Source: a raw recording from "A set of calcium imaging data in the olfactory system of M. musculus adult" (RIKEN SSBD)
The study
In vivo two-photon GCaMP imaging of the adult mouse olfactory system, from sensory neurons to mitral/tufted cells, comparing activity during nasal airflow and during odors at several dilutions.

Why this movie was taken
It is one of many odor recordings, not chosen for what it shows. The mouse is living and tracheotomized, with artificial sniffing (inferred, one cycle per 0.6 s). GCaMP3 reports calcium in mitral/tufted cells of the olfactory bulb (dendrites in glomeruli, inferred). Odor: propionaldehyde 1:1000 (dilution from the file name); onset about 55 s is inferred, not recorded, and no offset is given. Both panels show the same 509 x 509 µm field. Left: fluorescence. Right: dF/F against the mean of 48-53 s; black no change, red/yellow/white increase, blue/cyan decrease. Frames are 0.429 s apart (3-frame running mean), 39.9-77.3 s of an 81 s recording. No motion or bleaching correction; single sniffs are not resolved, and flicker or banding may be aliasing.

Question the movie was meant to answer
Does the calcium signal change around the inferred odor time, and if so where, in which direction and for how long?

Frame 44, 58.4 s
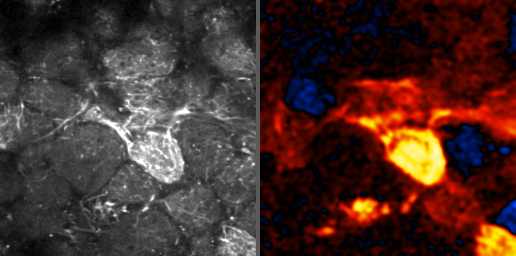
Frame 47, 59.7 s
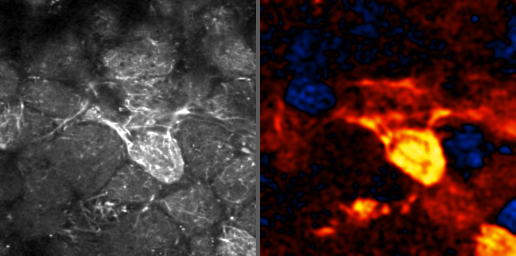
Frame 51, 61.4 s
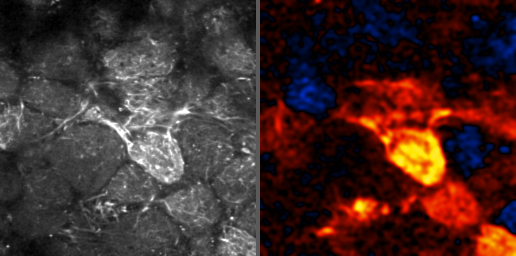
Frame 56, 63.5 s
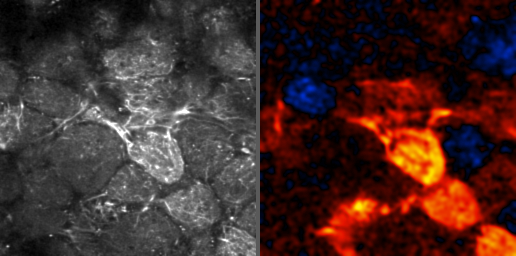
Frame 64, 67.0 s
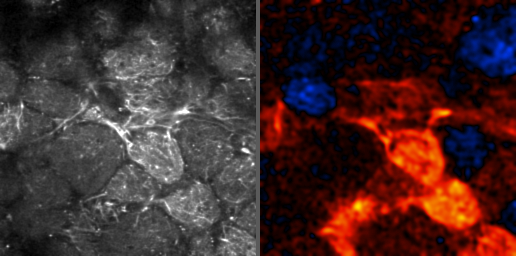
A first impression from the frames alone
One glomerulus ramps slowly, overtakes the early responders and runs on after they collapse. Frames show a rise visible from about 58 s, a plateau near 65 s while the central glomerulus is declining, continued strong signal at 68.3-69.6 s when the central one is at or below reference, and a run-down by about 74 s. GCaMP3 decay cannot explain both a roughly seven-second build-up and a several-second tail beside a glomerulus that collapses in about a second. Slow facilitating input is known from other work (PMC8059884). Persistent receptor activation, recurrent external tufted bursting or release from inhibition are inferences. The earlier summary reports the same pattern in two other recordings of this field, so chance is unlikely.

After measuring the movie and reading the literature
One smell-map unit builds slowly, outlasts its neighbours
During a smell lasting an estimated 12 seconds, one unit of the mouse's olfactory bulb brightens slowly over about eight to ten seconds and stays bright for two to four seconds after a neighbour has switched off, in all three recordings of one field; the cause was not tested.

What could not be tested comes first: nothing here records the odor, the sensory axons or inhibition, so the cause of this response is open. Odor times, about 55 to 67.5 s, are themselves inferred from the fast glomeruli.

Each olfactory-bulb glomerulus gathers the axons of one receptor type and the tufts of the mitral and tufted cells that read them. The movie shows calcium in those tufts during propionaldehyde. The central glomerulus leaps to +116% by 56.7 s, sags, and collapses at about 68 s with a time constant of 0.7 s. Its lower-right neighbour climbs at about 5% per second to 48% at 65.2 s, is still at 40% at 68.7 s, when the central one is below reference, and is back at baseline by 73-74 s. This happens in 3 of 3 recordings of one field, presumably one mouse, with a correlation of 0.98.

Lateral drift is under 0.3 pixel, the gray panel agrees, and the whole glomerulus moves as one. Averaging and sniff aliasing could delay a response by about a second at most, and the reference window makes no difference.

Three findings narrow the first reader's claim. The overtaking depends on units: in absolute fluorescence change, two of three recordings show it only as the central glomerulus switches off. One early responder, the lower-left tuft, is passed in relative units only near its collapse. And a lower-left strip ramps later and lasts longer, so the glomerulus is one of two of my 11 regions. A small early step may be spill from surrounding neuropil.

The indicator is an unlikely cause, since a neighbour falls in under a second, although inhibition may speed that fall. A concentration ramp common to all is unlikely, since three areas jump within about a second. A drive already slow at the input is the likeliest: glutamate onto the same kind of dendrite shows facilitating rises and prolonged decays that calcium follows (PMC8059884). Release from inhibition may add to the tail, because two adjacent glomeruli brighten as the central one turns off, in all three recordings. Against it, the glomerulus climbs while its neighbours are active. An accumulating product such as propionic acid is possible on tuning grounds only (PMC9352350). A linear filter of a square pulse fits imperfectly.

The class is known: slow rise and slow decay during 15 s odors in mitral cells and glomerular interneurons (PMC4219419). What remains is one clear example in glomerular tufts. The source paper could not be read, and its figure S4 probably uses these recordings. Axon imaging with a measured odor trace, varied duration and a propionic acid trial would decide.

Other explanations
1. Release from inhibition, as main cause of the tail about 25%, as a contributor about 50%. For: two neighbouring glomeruli brighten in all 3 recordings as the central one turns off (triangle 3.7-7.6% during the odor to 17.7-21.0% after; right -5.1 to -8.3% to +10.8 to +13.9%), and the slow glomerulus shows a small bump near 68.3-68.7 s in 2 of 3. Against: it climbs while its neighbours are active; no bump in the main movie; the bump is only 4-7%.
2. Ligand accumulation: a sticky contaminant, or an acid formed in nasal mucus (about 15%, a subset of the input account). For: co-tuning of acids and aldehydes of like chain length, acids effective at 100-1000 times lower concentration (PMC9352350). Against: no acid trial or odor trace; no paper that I could open links this to timing; the one search on it found nothing relevant.
3. Odor concentration ramp common to all receptors: about 3% as the whole cause, since central, corner and lower-left tuft reach half peak within about 1 s. A slow tail in concentration read out by a sensitive receptor is not excluded and overlaps with rival 2.
4. Indicator kinetics or buffering: about 3%; could lengthen the tail, but not give a 5 s half-rise.
5. Projection, averaging, excerpting or display: under 2%. Simulated 3-frame averaging of a 0.7 s response to sniffs gives half-rise and half-fall of at most 1.1 s, whatever the sniff period tried. The excerpt includes 15 s before onset. The choice of reference does not matter.
6. Lateral motion: under 2%. Axial motion not measured; unlikely because the silent glomerulus is steady.
7. Neuropil spill: may explain the early step; the outside ring reaches only 17-26% when the core is at 39-64%.

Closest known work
PMC4219419 (opened, passages) is nearest. Two-photon calcium imaging in anesthetized mice, 15 s odors: mitral cells and glomerular interneurons show heterogeneous courses, including 'slow rise and slow decay' and persistent increase during the odor; only about 25% peaked within 3 s; tufted cells adapted fast. Same: ramp, late peak, mixed time courses within one bulb. Differs: cells rather than glomerular tufts, other odors. Left as new: a side-by-side tuft example with propionaldehyde, in one field.
PMC8059884 (opened, passages): glutamate onto M/T dendrites shows facilitating rises and prolonged post-odor decay, repeatable over trials, matched by calcium. Differs: odors of a few seconds; passages read list the two features separately.
PMC3578271 (opened, passages): OFF and inhibited juxtaglomerular responses, OFF in 2% of 91 glomerular regions. Similar to the triangle and right glomeruli; different cells and dye.
PMC9352350 (opened, passages): aldehyde-acid co-tuning; bears only on rival 2.
PMC3610170 (opened, passages): M/T GCaMP2 dynamics; passages read do not describe this pattern.
Leads not read: Patterson et al. 2013 (PMC3761593, not openable) and Matsumoto et al. 2009, persistent mitral discharge (a reference).

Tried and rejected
- Lateral drift, single-dendrite origin, colour-scale artefact: rejected.
- Choice of reference, detector offset, 3-frame averaging and sniff aliasing as causes of ramp and tail: rejected.
- 'Overtakes the early responders' as a feature independent of unit: rejected; timing changes between dF/F and absolute change.
- 'Only one glomerulus': rejected; the lower-left strip also ramps and lasts longer.
- Linear filter of a square pulse: imperfect fit.
- Not run: two last searches, refused by the limit; axial motion; any test of cause.

